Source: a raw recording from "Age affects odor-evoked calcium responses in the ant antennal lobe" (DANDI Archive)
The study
The authors image odour-evoked calcium signals in the antennal lobe of living clonal raider ants (Ooceraea biroi) and ask whether odour coding differs between young, nurse-like ants (about two weeks old) and older, forager-like ants (about two months old). Five general odorants and two alarm pheromones were given, at 3% or 48% in paraffin oil.

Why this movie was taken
It is one of many trials in that collection, here a 16-day-old clonal line B worker given 48% isopropanol, a general odorant, triggered from 2.4 to 7.4 s. GCaMP6s in Orco-positive olfactory sensory neurons reports calcium in their axons in the glomeruli. Two-photon, right antennal lobe; up is lateral, right anterior, though the picture may be rotated or mirrored. Top row: mean of 4 planes 25-70 µm deep; bottom: 4 planes 85-130 µm deep. Left: fluorescence; right: change from the first 3 volumes (dark grey none, brighter a rise, black a fall). 40 volumes, 1.21 s apart, 0-47.18 s; 0.385 µm per pixel. Only 8 of 33 planes are used, so some glomeruli are missed. Planes are aligned in x and y only: depth shifts can cause flicker or mottling, and bleaching slow dimming.

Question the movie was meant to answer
Does calcium in the antennal lobe of this young ant change around the isopropanol stimulus, and if so where, when and for how long?

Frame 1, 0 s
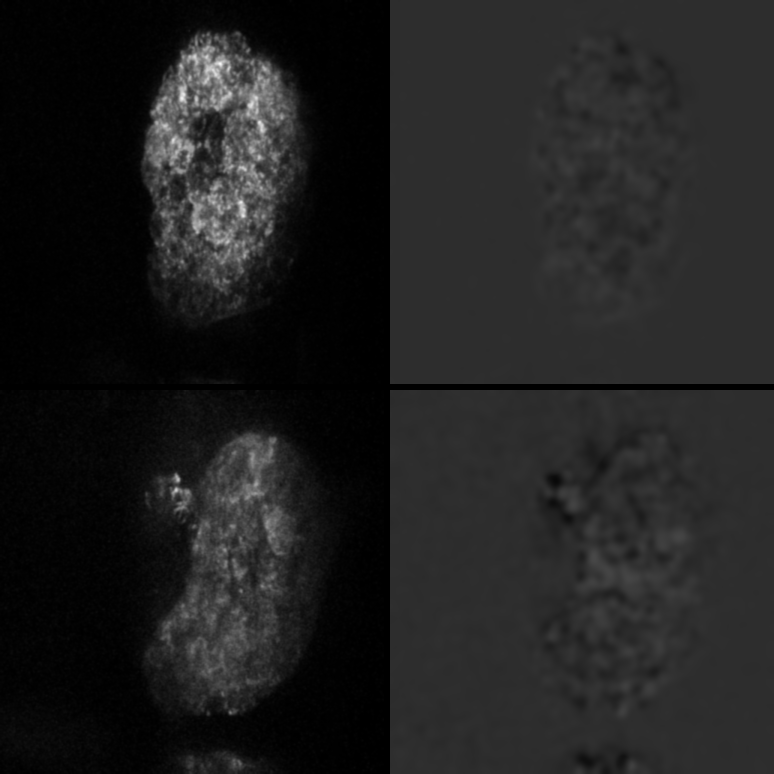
The antennal lobe is the ant's first olfactory relay, and its Orco-positive sensory neurons are at rest here, before isopropanol is triggered. Their cell bodies lie in the antenna, and only their axon endings are in view, packed into glomeruli. Each neuron typically pairs one odorant receptor with the co-receptor Orco to form an odour-gated cation channel, and axons from neurons sharing a receptor generally converge on the same glomerulus. An odour should therefore make the neurons fire and let calcium into the terminals of particular glomeruli, where GCaMP6s brightens. The trial asks which of these inputs isopropanol recruits in a young worker, and for how long.

Resting GCaMP6s already outlines the lobe at both depths, in a granular texture that fits densely packed axon terminals. The dark pocket in the shallow lobe lacks labelled axons and may be a tract, trachea or unlabelled core. Beside the deep lobe, a small bright cluster is perhaps an axon bundle or a separate glomerular group. The change maps show only weak mottling, with paired dark and light spots at that cluster suggesting slight movement. No glomerulus stands out as active, although this volume is part of the baseline, so near-zero change is expected.

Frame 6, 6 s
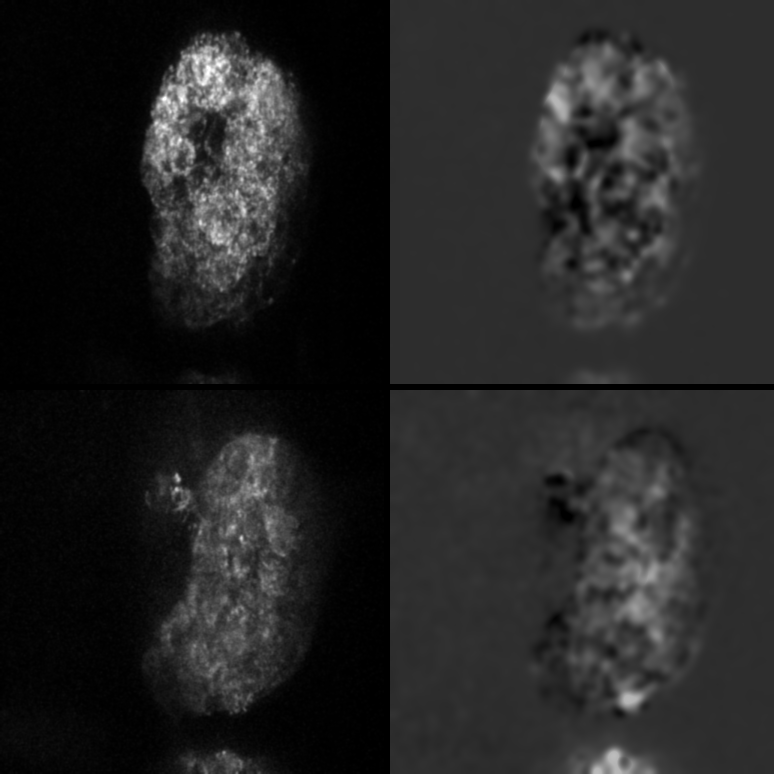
Within a few seconds of the isopropanol trigger, the antennal lobe departs from rest, but the brain has also shifted, so sensory input and movement are mixed. The shift shows first. By 4 s the cluster beside the deep lobe and part of the lobe's edge have darkened, and by 5 s the grain of the shallow lobe has rearranged into neighbouring rises and falls. A faint glow from the separate labelled structure beyond the lobe's end has also entered the shallow planes, as if tissue moved in depth. The ant may have flexed muscles in reaction to the odour, or moved by chance.

Calcium entry probably begins on top of this, because the axons' raw fluorescence starts to climb at about 5 s at both depths and is some 13% above rest by 6 s. In the deep lobe, central and side regions brighten broadly with few matching falls, probably as several glomeruli receive spikes from the antenna. In the shallow lobe, the rise is stronger in the half away from the separate structure, while paired falls remain elsewhere. The strongest deep spot, at the lobe's end, brightens together with the separate structure, so displacement could explain both. Whether the rise fades after the odour stops should help separate the two.

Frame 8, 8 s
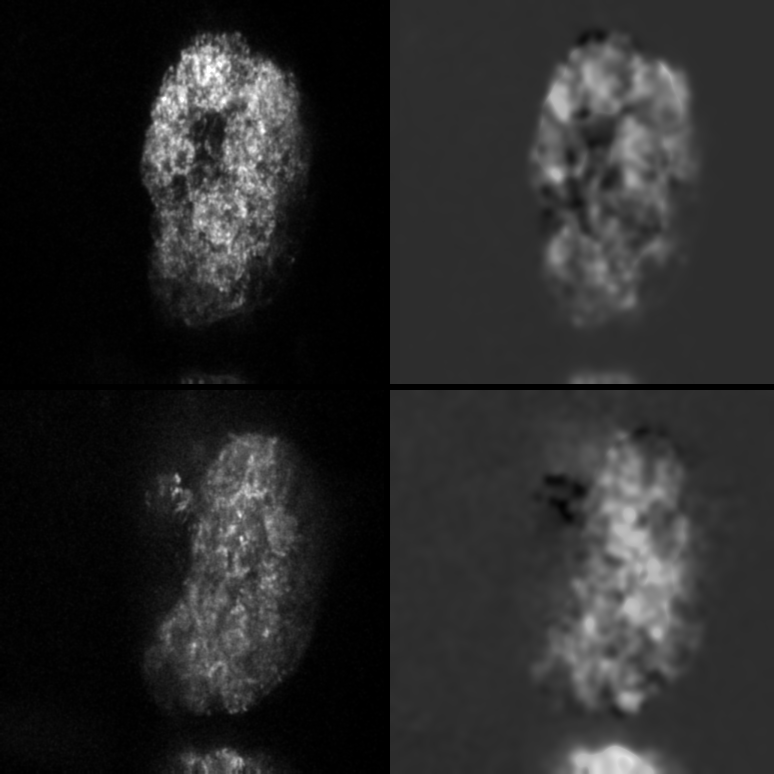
The sensory axons now probably carry a broad calcium rise, because both depths brighten further between 6 and 8 s. The deep lobe builds volume by volume, strongest along its centre and outward on the side away from the small cluster, while its formerly dark flank turns to a rise. In the shallow lobe, falls shrink to a zone around the unlabelled pocket, and rounded patches rise together, as if several glomeruli receive input. Meanwhile the cluster's loss barely changes, so the earlier displacement alone explains this growth poorly, though continued depth movement could still contribute.

Many receptor types may detect isopropanol at this high concentration, giving overlapping input rather than one isolated glomerulus. The rise persists at 8 s, just past the nominal trigger end; odour clearance and slow GCaMP6s decay could both prolong it. The separate structure also brightens strongly. If medial lies that way, it may be the opposite antennal lobe responding too, but movement into view remains possible.

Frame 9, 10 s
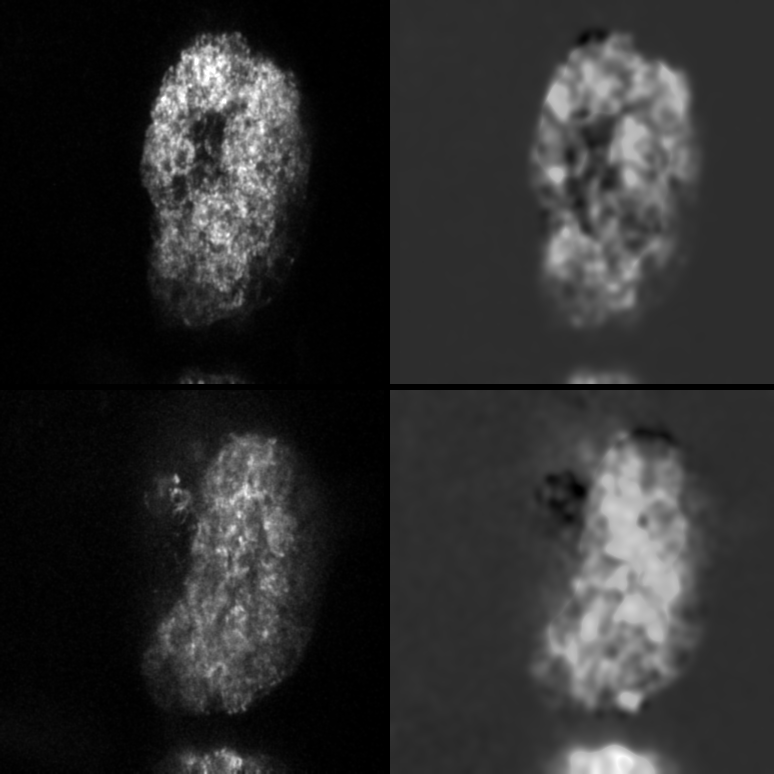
The deep sensory terminals are still gaining signal about 2.6 s after the nominal trigger end. Between 8 and 10 s, separate rises along the deep lobe's centre merge into an almost continuous column, and the raw fluorescence of the deep lobe climbs from about 35% to more than 50% above rest. Slow GCaMP6s decay could hold a signal up, but would not readily make it climb this long. Probably isopropanol reached the antenna late or lingered there, so many receptor types kept driving spikes and calcium entry. The shallow lobe rises too, by about 40%, mainly in patches beside the unlabelled pocket and toward the separate structure, so recruitment looks uneven between glomeruli.

The earlier displacement is still there: the small cluster stays dark and the deep lobe's far rim is dim. Yet the cluster's brightness hardly changes while the lobe climbs, and the grain of the axons shifts no more from one volume to the next than it did before the odour. Fresh movement into brighter neuropil is therefore a poor explanation for this step. A later decline in the column while these dark zones persist would favour calcium further.

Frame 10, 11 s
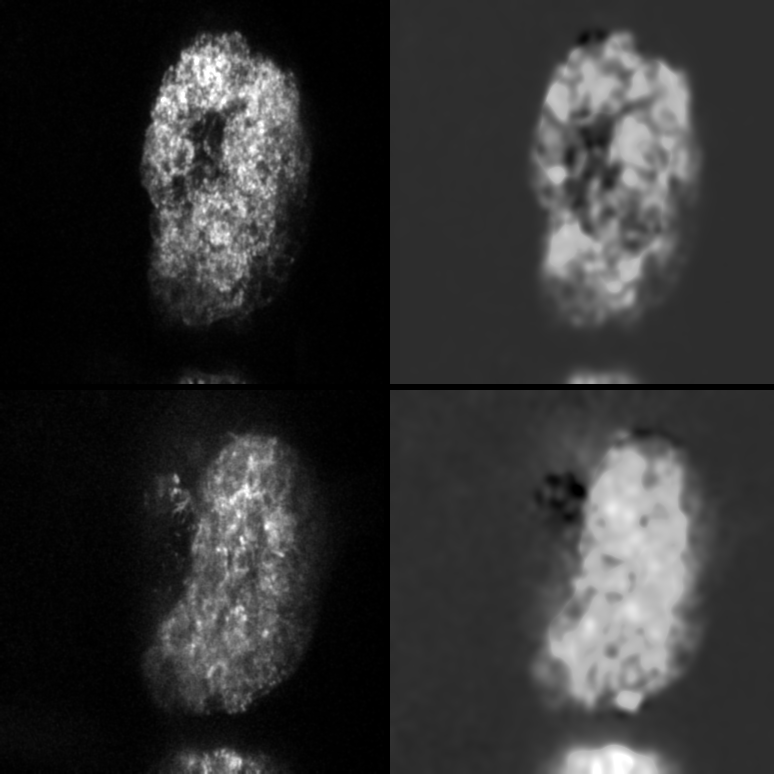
The deep sensory axons make their sharpest step so far. In a single volume, the gain spreads from the central column to nearly the whole deep lobe, leaving only small islands of weaker change, and the axons' raw fluorescence jumps from roughly 55% to 80% above rest. The small cluster's loss hardly grows, the lobe keeps its outline and the same grain is simply brighter, so movement explains this step poorly. Calcium still entering many terminals is the better reading, more than 3 s after the nominal trigger end, perhaps because odour lingers at the antenna.

The near-uniformity is notable. In earlier imaging of this species, odours usually activated sparse sets of glomeruli, so this points to unusually broad recruitment by strong isopropanol. The same ant's other isopropanol trial also brightens across the deep lobe, whereas its ethanol trial shifts the tissue but leaves the deep lobe near baseline. Broad recruitment therefore seems to belong to the odorant.

The shallow lobe responds less evenly: patches near the separate structure and along the pocket's flank strengthen, while the tissue around the pocket stays close to baseline.

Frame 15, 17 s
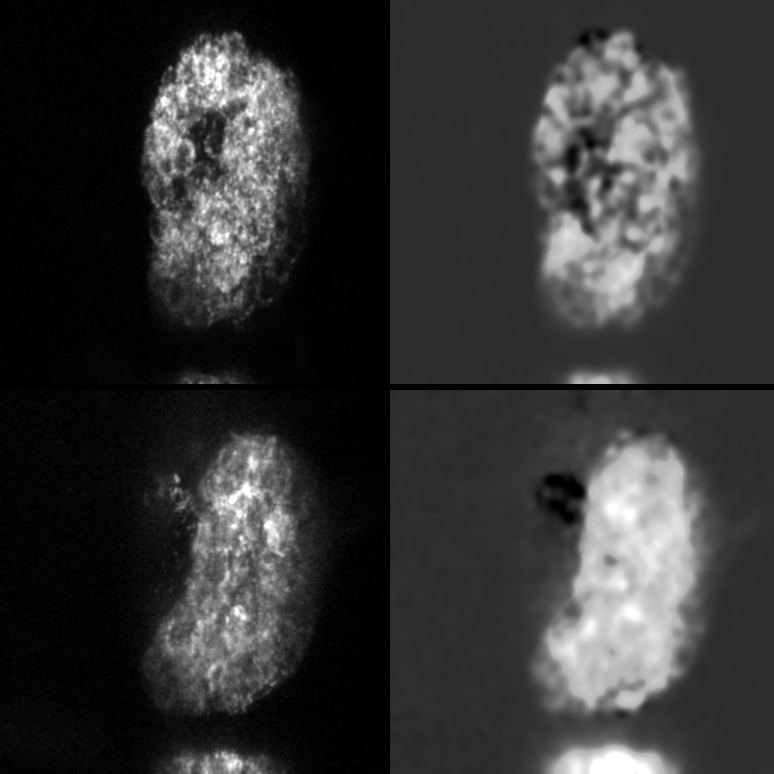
The deep sensory axons have not started to recover almost 10 s after the nominal trigger end: the remaining weak islands in the deep lobe fill in by about 13 s, and its raw fluorescence then holds at about twice the resting level. GCaMP6s normally decays within a few seconds of firing ending, so calcium would need continued drive, perhaps from isopropanol lingering at the antenna. Some odorants also leave prolonged calcium in fly olfactory sensory axons after they are removed (PMC5960692). The shallow axons behave differently, peaking about 60% above rest near 13 s and already slipping slightly by 17 s.

A second movement overlies this plateau. From about 15 to 17 s the small cluster's loss deepens, and the shallow falls beside the unlabelled pocket darken and lengthen while small round rises appear next to them. In raw fluorescence, dark gaps beside the pocket also become clearer, as if a slightly different section of neuropil were in view. The deep signal neither jumps nor drops with this movement, so depth displacement does not set the plateau, although it does distort the shallow map.

Two shallow patches toward the separate structure stand out within the wider response: they strengthen by about 13 s, to more than twice rest, and persist through that later rearrangement.

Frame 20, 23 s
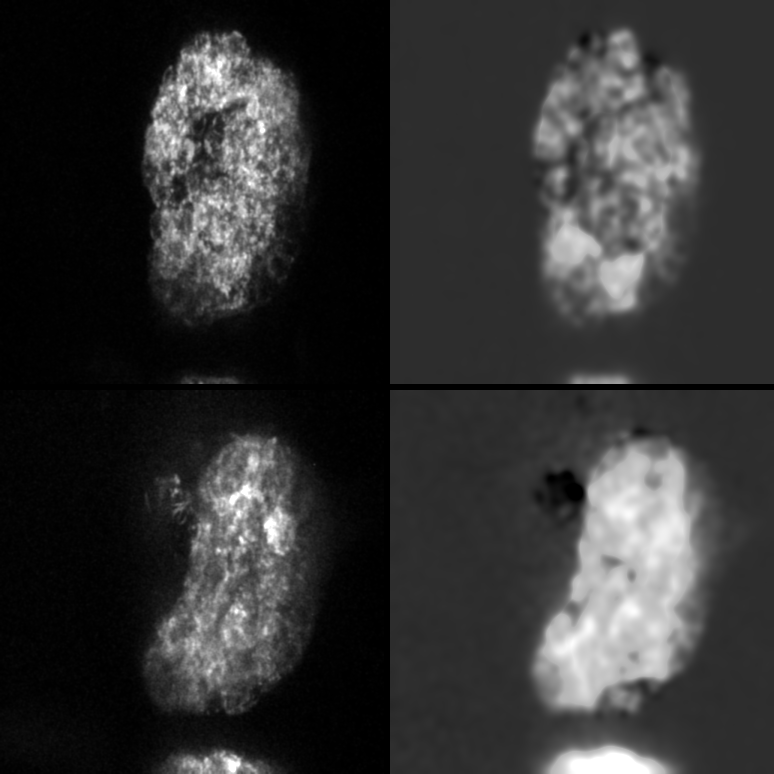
Two groups of shallow sensory terminals now separate from their surroundings, making them the clearest candidates for individual glomeruli still loaded with calcium. Between 17 and 23 s the gain over much of the shallow lobe weakens, while the two patches nearest the separate structure stay more than twice as bright as at rest, lose the bridge between them and gain sharp, rounded-to-angular borders, as packed glomeruli would. Sustained firing, perhaps from lingering isopropanol, could keep them high more than 15 s after the nominal trigger end.

The brain partly returns from its latest shift. The falls beside the unlabelled pocket ease mostly by 19 s, and the shallow grain again resembles the resting lobe more closely. The small cluster's loss contracts toward the lobe, and by 23 s a weak notch opens at the deep lobe's end, where local displacement probably persists. The rest of the deep lobe stays near its plateau, about twice rest, throughout this partial return, which argues against a lasting depth offset as the source of the gain. A compact patch on the side away from the cluster is even still climbing, to nearly three times rest, so the deep terminals do not all reach their peak together.

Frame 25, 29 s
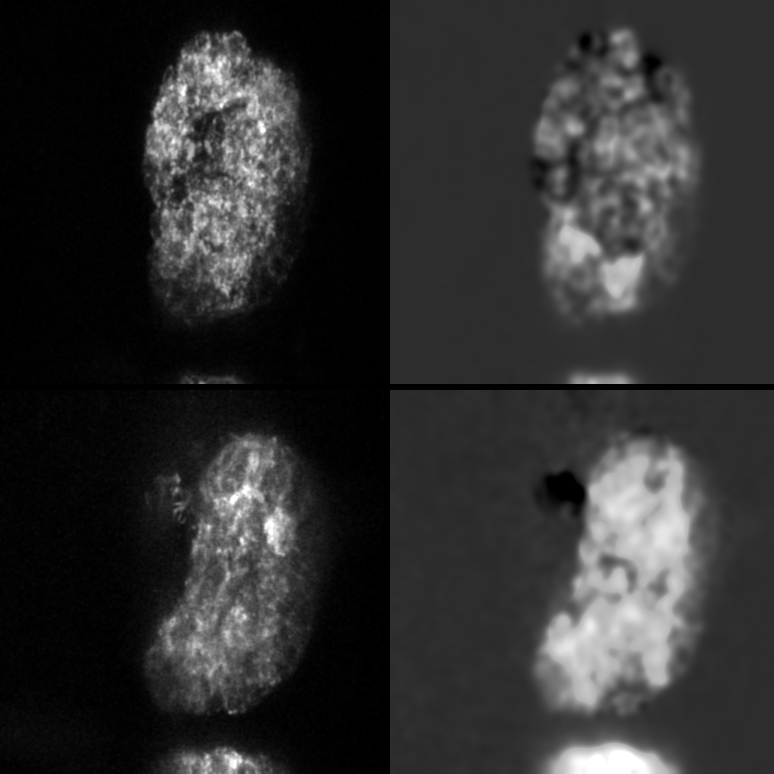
The deep sensory axons show their first sign of recovery, about 20 s after the nominal trigger end. From about 25 s, weaker islands open and widen step by step through the middle of the deep lobe and near its far end, and raw fluorescence of the deep lobe slips from about 2.1 to 1.9 times rest. The small cluster's loss persists and becomes more solid, so the brain has not simply returned to its starting position. By the test I set earlier, this favours calcium being cleared from the terminals. Bleaching adds little, because the same ant's ethanol trial dims by only about 1% at either depth over a comparable stretch, against about 11% here.

The shallow lobe recovers in parallel, losing about the same fraction. The two shallow candidate glomeruli fade together, each by about a tenth, and their bright areas contract, one from its outer side toward an angular core. Their inputs therefore seem to be waning at similar rates. Slow movement also continues, because falls along the shallow lobe's rim and beside its pocket deepen again and the pocket itself begins to narrow.

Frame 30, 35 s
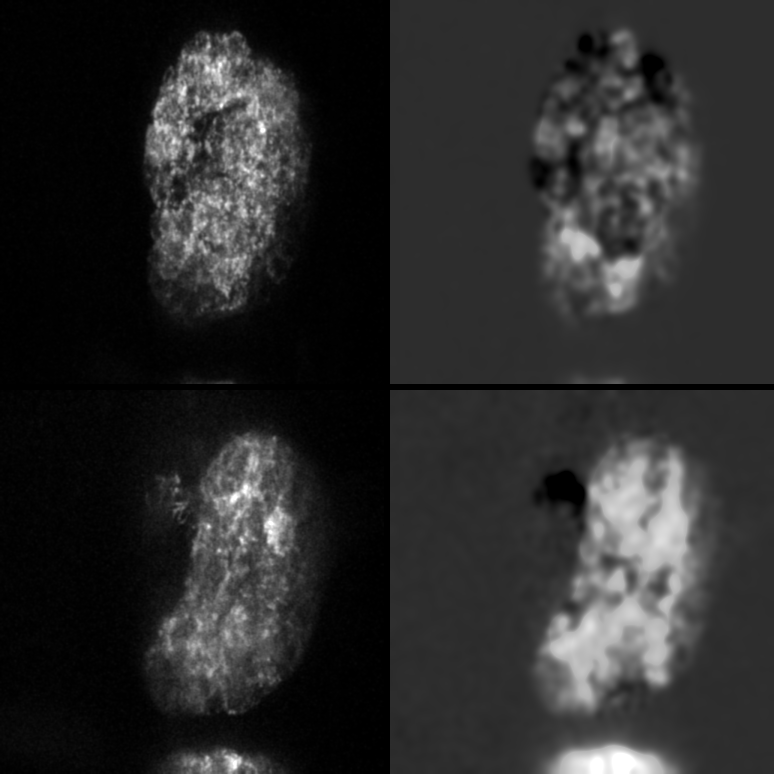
The deep sensory axons keep losing gain slowly, almost 28 s after the nominal trigger end. Weak islands through the middle of the deep lobe widen and begin to join, and new gaps appear within its far part, yet the lobe remains about 65% brighter than at rest. GCaMP6s decay alone should have finished long ago, so the terminals would need slowly fading drive, perhaps from clearing isopropanol. The loss, about a tenth at either depth in 6 s, is faster than the bleaching seen when this ant smelled ethanol.

Both shallow candidate glomeruli keep shrinking at similar rates, and the one nearer the separate structure pales around a small core. Each still holds about 80% above rest, well ahead of the shallow lobe as a whole.

Movement still contributes. The unlabelled pocket keeps narrowing, so a different section of shallow neuropil is gradually coming into view. The separate structure's edge nearly vanishes from the shallow planes between 34 and 35 s while staying bright in the deep ones, too abrupt for this gradual recovery. The small cluster's loss persists and the shallow rim's falls enlarge, so the brain has not simply returned to its starting position.

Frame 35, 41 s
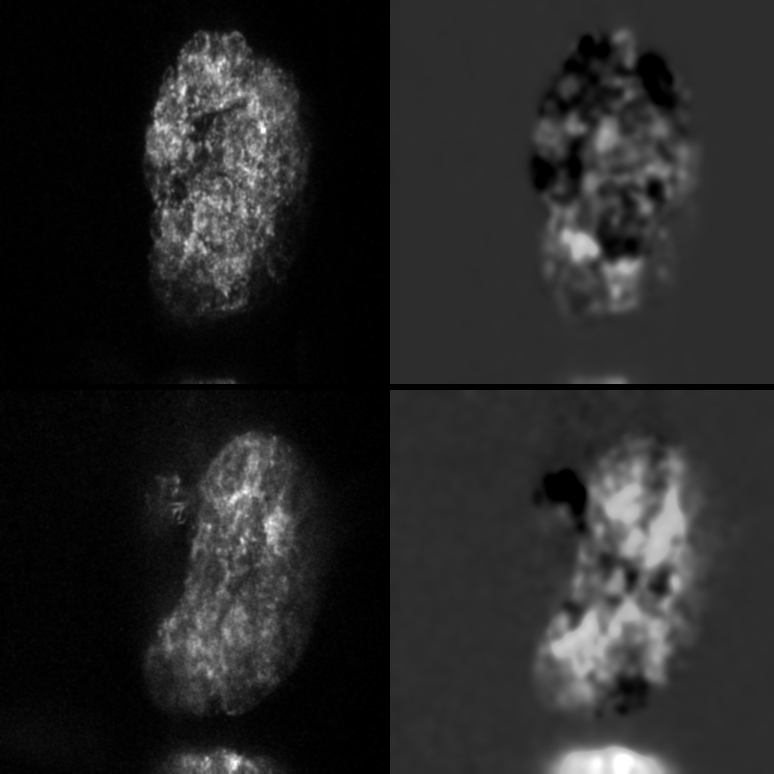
The deep lobe's sensory axons lose gain more widely, almost 34 s after the nominal trigger end, and the former plateau breaks into separate patches. The weak islands across its middle join volume by volume into a band, leaving one remnant on the cluster's half of the lobe and another toward the separate structure. Mean deep fluorescence is still about 40% above rest, so most of this fall is probably calcium clearing from the terminals. Clearance should stop at rest, however. Instead, spots in the band and a growing notch at the far end fall slightly below baseline, as do more places along the shallow rim and beside the pocket. Accumulated bleaching and local drift probably supply that deficit, with suppressed spontaneous firing a less likely cause.

The two shallow candidate glomeruli now part ways: the one nearer the separate structure fades to moderate gain, while its neighbour keeps a bright core. Input to the first may be ending sooner, but the pocket is still narrowing, so tilting or drifting tissue could carry part of it out of these planes. The cluster's persistent, slightly extended loss still indicates displacement.

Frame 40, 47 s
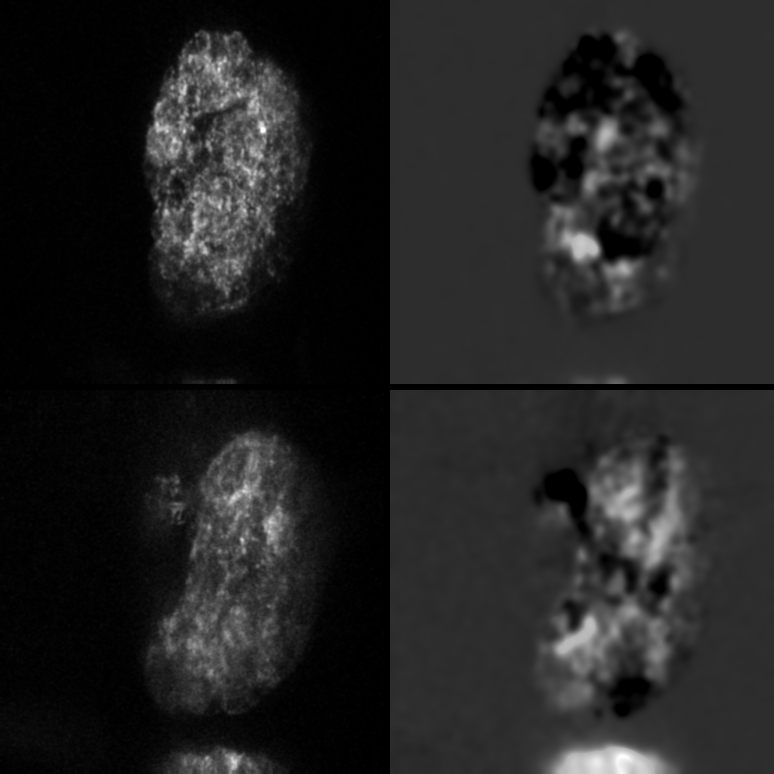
The deep lobe's sensory axons keep losing gain to the end of the recording, almost 40 s after the nominal trigger end. Both remnants of the plateau pale together, leaving one narrow bright strip toward the separate structure, while the middle band and far-end notch sink further below baseline. Shallow falls enlarge and merge too, and both candidate glomeruli fade, the neighbour to a small rounded core. The axons' grain holds nearly steady while the deep lobe drops by about 16% in 6 s, several times the loss over the same seconds in this ant's ethanol trial. Calcium clearance therefore probably still dominates, and the deep mean ends about 20% above rest. The shallow mean ends about 5% below rest, a deficit that accumulated bleaching can explain.

The separate structure stays strongly raised and the cluster's loss persists. The pocket, broad at first, has shrunk to a narrow slit, so the brain moved near the trigger and then drifted slowly through the second half of the recording. That drift reshapes the local pattern, but it does not track the lobe's rise and fall. Isopropanol driving sensory input across the deep lobe, with a slow return toward rest, remains the best account of this trial.

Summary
Orco-positive sensory neurons detect odour in the antenna and send axons to glomeruli, where calcium entry brightens GCaMP6s. At 0 s the terminals were near baseline. The brain visibly moved at 4-5 s, and from about 5 s the axons gained signal at both depths. The deep lobe's gain became nearly lobe-wide by 11 s and held at about twice rest from 13 to 24 s, well past the nominal trigger end at 7.4 s. The shallow lobe peaked about 60% above rest near 13 s, less evenly, with two glomerulus-like patches outlasting their surroundings. The deep lobe declined from about 25 s, lost half its gain by about 38 s, and ended about 20% above rest, with some parts below it.

Movement runs through this without tracking the response. The brain shifted near the trigger, shifted again and partly returned between 15 and 19 s, then drifted, narrowing the shallow pocket to a slit by 47 s. Bleaching explains the small final deficits, but not the main decline.

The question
Yes: calcium in the antennal lobe very probably rises in response to isopropanol. It starts about 5 s into the recording, 2-3 s after the trigger, spreads across nearly the whole deep lobe by 11 s, plateaus to about 24 s and is still declining at 47 s. In the shallow lobe it is weaker and patchier, peaking near 13 s, with two patches toward the separate structure clearest at 23-35 s.

Other trials support this. A second isopropanol trial in this ant and one in each of two other young ants also brighten across the deep lobe from 5-6 s and decline over tens of seconds. This ant's ethanol trial shows tissue movement and slow dimming of about 15%, with a local shallow rise but no deep one. The exact set of glomeruli remains uncertain, because movement distorts the local maps and only 8 of 33 planes are shown. I examined no paraffin-oil-only trial.

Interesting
1. The response outlasts the trigger by more than 30 s. Isopropanol may linger at the antenna, or the neurons may keep firing; some fly sensory axons also show prolonged calcium after odour offset (PMC5960692). Confidence in the long duration is high, but not in its cause. Measuring odour concentration at the antenna with a photoionisation detector, while recording sensilla, would separate these.

2. The separate structure lies toward the midline and brightens several-fold, as it also does in this ant's other isopropanol trial but hardly in its ethanol trial. It is probably the opposite antennal lobe responding too, although movement changes how much of it is visible. Imaging both lobes fully would test this.

3. The small cluster beside the deep lobe loses about a tenth of its signal near the trigger and about 30% by the end, while the lobe rises. It does not dim in this ant's other isopropanol trial, so displacement out of these planes is more likely than reduced firing. Following it through the full stack would show whether its total fluorescence falls.

